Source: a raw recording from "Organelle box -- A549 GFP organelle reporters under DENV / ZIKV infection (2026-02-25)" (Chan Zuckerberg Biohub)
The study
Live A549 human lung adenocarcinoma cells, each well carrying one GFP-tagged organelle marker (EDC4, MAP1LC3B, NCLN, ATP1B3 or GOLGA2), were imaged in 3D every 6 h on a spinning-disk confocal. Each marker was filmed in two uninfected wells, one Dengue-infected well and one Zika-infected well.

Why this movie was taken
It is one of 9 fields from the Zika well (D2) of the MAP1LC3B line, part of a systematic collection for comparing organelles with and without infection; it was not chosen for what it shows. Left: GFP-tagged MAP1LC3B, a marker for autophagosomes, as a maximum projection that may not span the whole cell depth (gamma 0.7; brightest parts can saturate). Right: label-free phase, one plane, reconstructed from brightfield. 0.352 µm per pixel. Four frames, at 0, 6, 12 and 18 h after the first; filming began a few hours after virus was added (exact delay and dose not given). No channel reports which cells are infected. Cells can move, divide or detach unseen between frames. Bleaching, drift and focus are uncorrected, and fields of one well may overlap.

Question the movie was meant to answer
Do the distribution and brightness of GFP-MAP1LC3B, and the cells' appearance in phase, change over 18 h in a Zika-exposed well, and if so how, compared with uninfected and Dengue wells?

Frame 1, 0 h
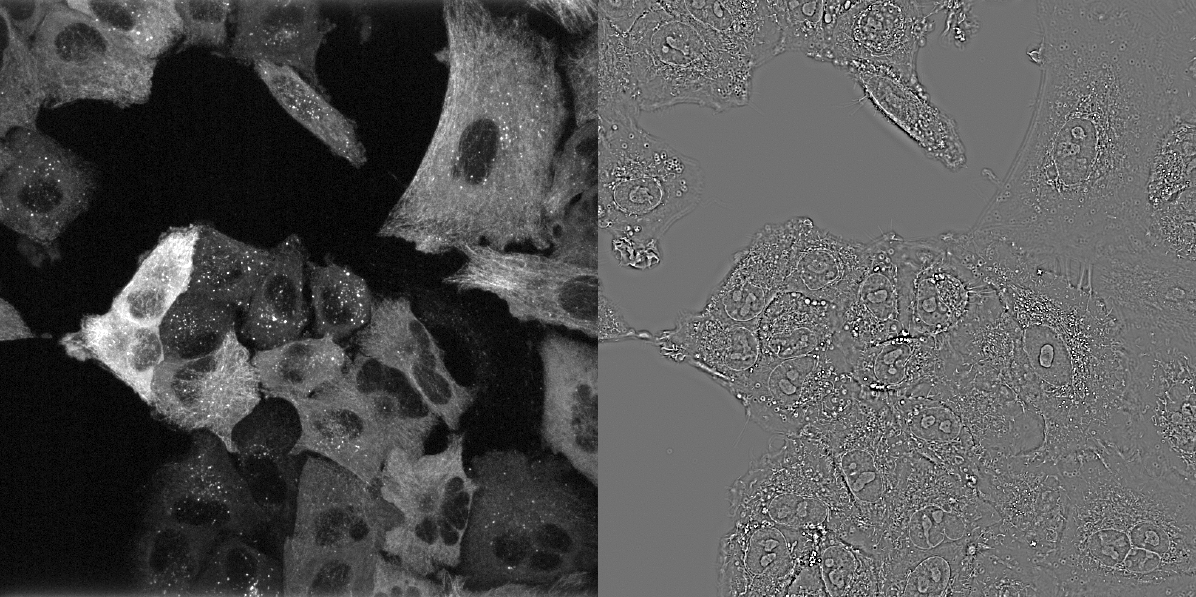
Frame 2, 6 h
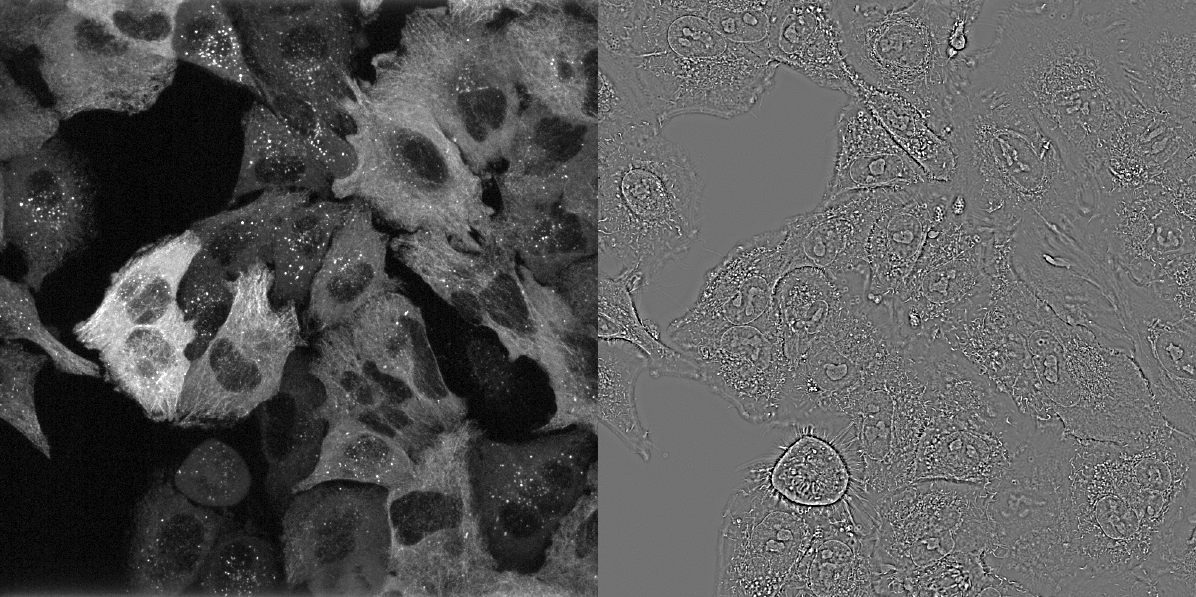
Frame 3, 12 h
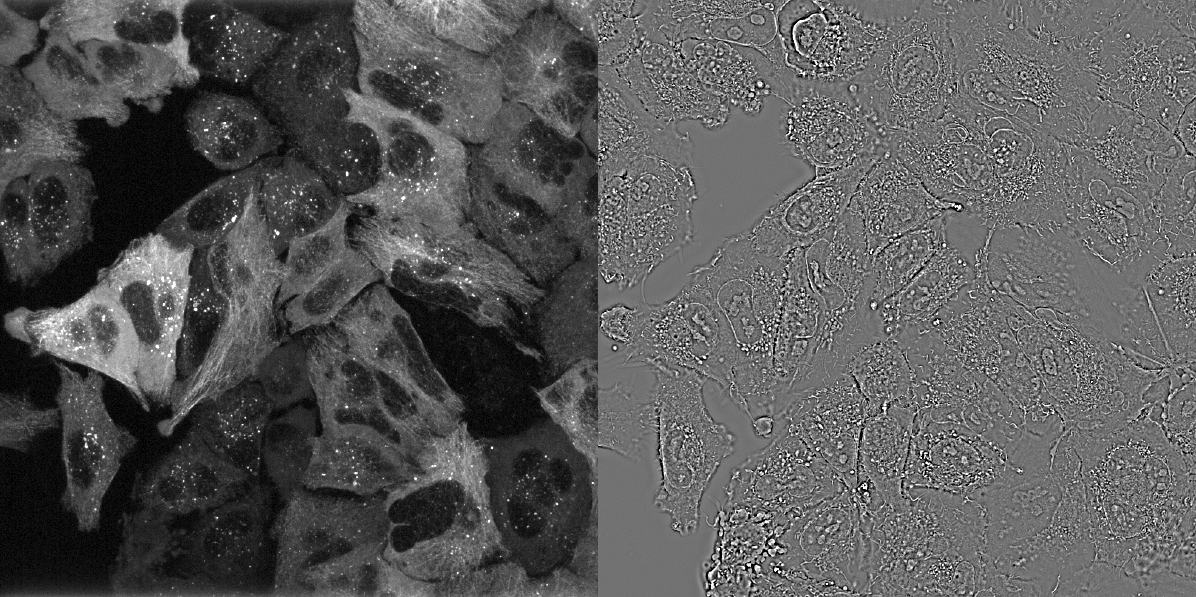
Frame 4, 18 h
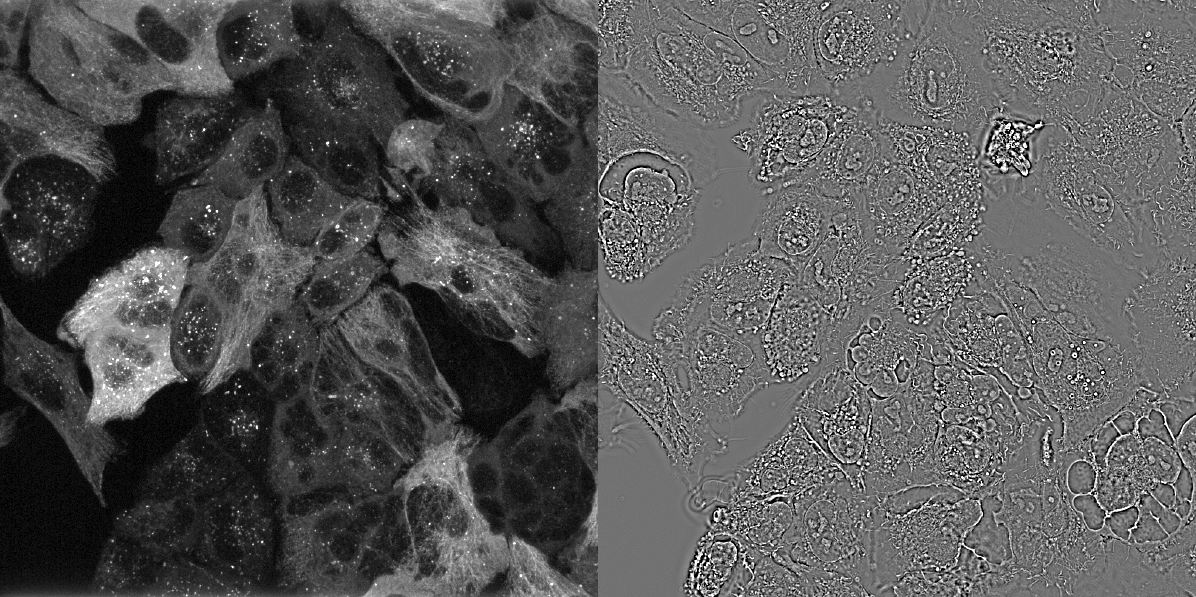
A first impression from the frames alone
A multinucleate cell fills with large LC3B-negative vacuoles within one 6 h interval while losing its puncta. Frames: at 12 h the probable same cell is flat, with many LC3B puncta and no large vacuoles. At 18 h phase-clear compartments crowd around its nuclei, GFP-MAP1LC3B is excluded from them, no bright LC3B rim is visible, and puncta are fewer (about 43 to 18 by the earlier count). Known: Zika can swell ER into vacuoles during a paraptosis-like death, and noncanonical LC3 lipidation or autophagosome enlargement would usually label the limiting membrane. Inference: the vacuoles are probably swollen ER, endosomes or macropinosomes. The fall in puncta could mean autophagosome formation stopped, autophagosomes were consumed, or puncta were pushed out of the projected depth. Vacuolation together with puncta loss, while the rest of the field gains puncta, suggests a separate late state.

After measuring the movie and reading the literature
Zika-well cell fills with huge clear vacuoles
In a Zika-exposed dish, one cell with three nuclei filled within six hours with large clear bubbles that had no bright rim of the autophagy marker, which fits a change already known for Zika; this cell also lost bright autophagy dots, but of three bubble-containing cells measured it was the only one that did.

What is untested comes first: no channel marks infection, ER, endosomes or death, single planes are not available, and there is one well per virus. Cause, membrane origin and fate are inferred.

The first reader saw a real event in one cell. A dim, trinucleate cell at the lower right can be followed through all four frames by its nuclei, GFP level and neighbours. It has no large vacuoles through 12 h. At 18 h roughly a dozen clear chambers, one about 9 by 12 µm, ring its nuclei. It was multinucleate from the first frame, so multinucleation did not arise with the vacuoles.

GFP-LC3B is excluded from the chambers: their centres are as dark as nuclei (5-11 against 8-12) while perinuclear cytoplasm reads 16-19. Four of four profiles lack a bright shell, which argues against giant autophagosomes; a faint rim could be lost in projection.

Bright puncta fell from 49 to 21 at a fixed cut and from 34 to 11 relative to the cell's own brightness. Against this, a looser relative cut shows almost no change (51 to 47), and the 0 h count by the stricter relative cut was only 17. Mean GFP fell by a quarter. Nearby cells stay sharp, so frame-wide blur is not the cause, but the projection may miss displaced puncta.

Large clear compartments occur at 18 h in 2 of 3 Zika fields, 0 of 3 uninfected and 0 of 1 Dengue, judged by eye and unblinded. By field that is p = 0.14, and one Zika field was defocused. The rosette form was seen once.

The coupling to punctum loss fails in the other measured cells: it holds in 1 of 3. The left-edge cell gained a crescent vacuole between 12 and 18 h, lost a third of its mean GFP and kept its bright puncta (55 to 53); a vacuolated centre cell has 24. Bright-spot density in the main field did not rise, so the contrast with a field gaining puncta is not supported.

The best explanation is Zika's known cytopathic vacuolation, described as ER-derived and paraptosis-like in the nearest paper opened (also). The primary paper could not be opened. Macropinosome swelling is the main rival. The NCLN line and a fluid-phase tracer would separate the two. One cell with a crescent compartment at 12 h looked flat at 18 h, so vacuolation need not be terminal. What is left as new is only this single-cell A549 example with a 6 h bound on onset.

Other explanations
1. Swollen macropinosomes or endosomes (methuosis-like), about 20%. For: A549 carries K-Ras G12S and can be driven into methuosis by a drug; in MCF7 cells such vacuoles did not coincide with GFP-LC3. Against: no inducing drug is recorded here, and cells in other wells lacked them. GFP-LC3 cannot separate this from ER.
2. Fluid pockets between cells, membrane invaginations or blebs, about 10% for this cell. For: some clear spaces at the bottom of the field lie between cells; the left vacuoles sit at the cell edge; the oval in uninf2_5 is a cell-free gap. Against: compartments ring the nuclei with GFP-positive cytoplasm between and outside several of them; blebs should contain soluble GFP.
3. Autophagosome or LC3-lipidated swelling, under 5%: no bright rim, though a weak rim in single planes is possible.
4. Punctum loss by projection or display: not excluded. The archive projection may not span the whole depth and vacuoles may push puncta out of it; whole-cell GFP also fell. Against frame-wide blur or bleaching: nearby cells in the same frame keep sharp fibres and bright puncta.
5. Swap of cell between frames: unlikely.
6. Transient, non-lethal vacuolation: one top cell with a crescent compartment at 12 h looks flat at 18 h.
7. Crowding or culture stress independent of virus: not excluded with one well per condition.

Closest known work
Nearest opened: PMC6971992 (passages), a review: time-lapse and electron microscopy showed extensive ER-derived vacuoles in Zika-infected cells leading to paraptosis-like death. Same: large vacuoles seen by time-lapse. Differs: the passages read do not describe A549 or GFP-LC3 puncta tracking. Left as new here: only a single-cell A549 example with GFP-LC3B and a 6 h bound on onset.
Monel et al. 2017 EMBO J (PMC5470047), its primary source: tried, not in the open collection, so what it shows on LC3 or A549 is unchecked.
PMC7508361 (opened by passages): Zika-infected human myoblasts, strong vacuolation at 48 h by electron microscopy without alterations typical of autophagy. Differs: cell type, time, no single-cell sequence.
PMC9431523 (opened by passages): Zika cytopathic effect in A549 by impedance and light microscopy. Same cell line and virus; no vacuole or LC3 description in the passages returned.
PMC9267113 (opened by passages): drug-induced methuosis in A549; vacuoles distinct from GFP-LC3 in MCF7. Differs: drug, not virus.
PMC5977252, not opened (abstract): Zika raises LC3 dots in endothelial cells.
PMC9555206, not opened (abstract): heparin inhibits Zika-induced vacuoles in neural progenitors.

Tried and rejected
Automatic detection of enclosed smooth compartments in phase missed the obvious vacuoles, failing its positive control, so its near-zero counts are discarded and vacuolated cells were counted by eye. The field-wide spot count mixes puncta with fibres and noise in bright cells; it is used only to say that no gain was shown. Apparent vacuole in uninf2_5: a cell-free gap, dark in GFP. Bright bubbles in Dengue field 7: small refractile granules. A check failed (movie name not accepted); the same folder was drawn in a check. My first draft said the left-edge cell's outline shrank; mean and sum in a check show it did not (about 7450 to 7650 pixels).

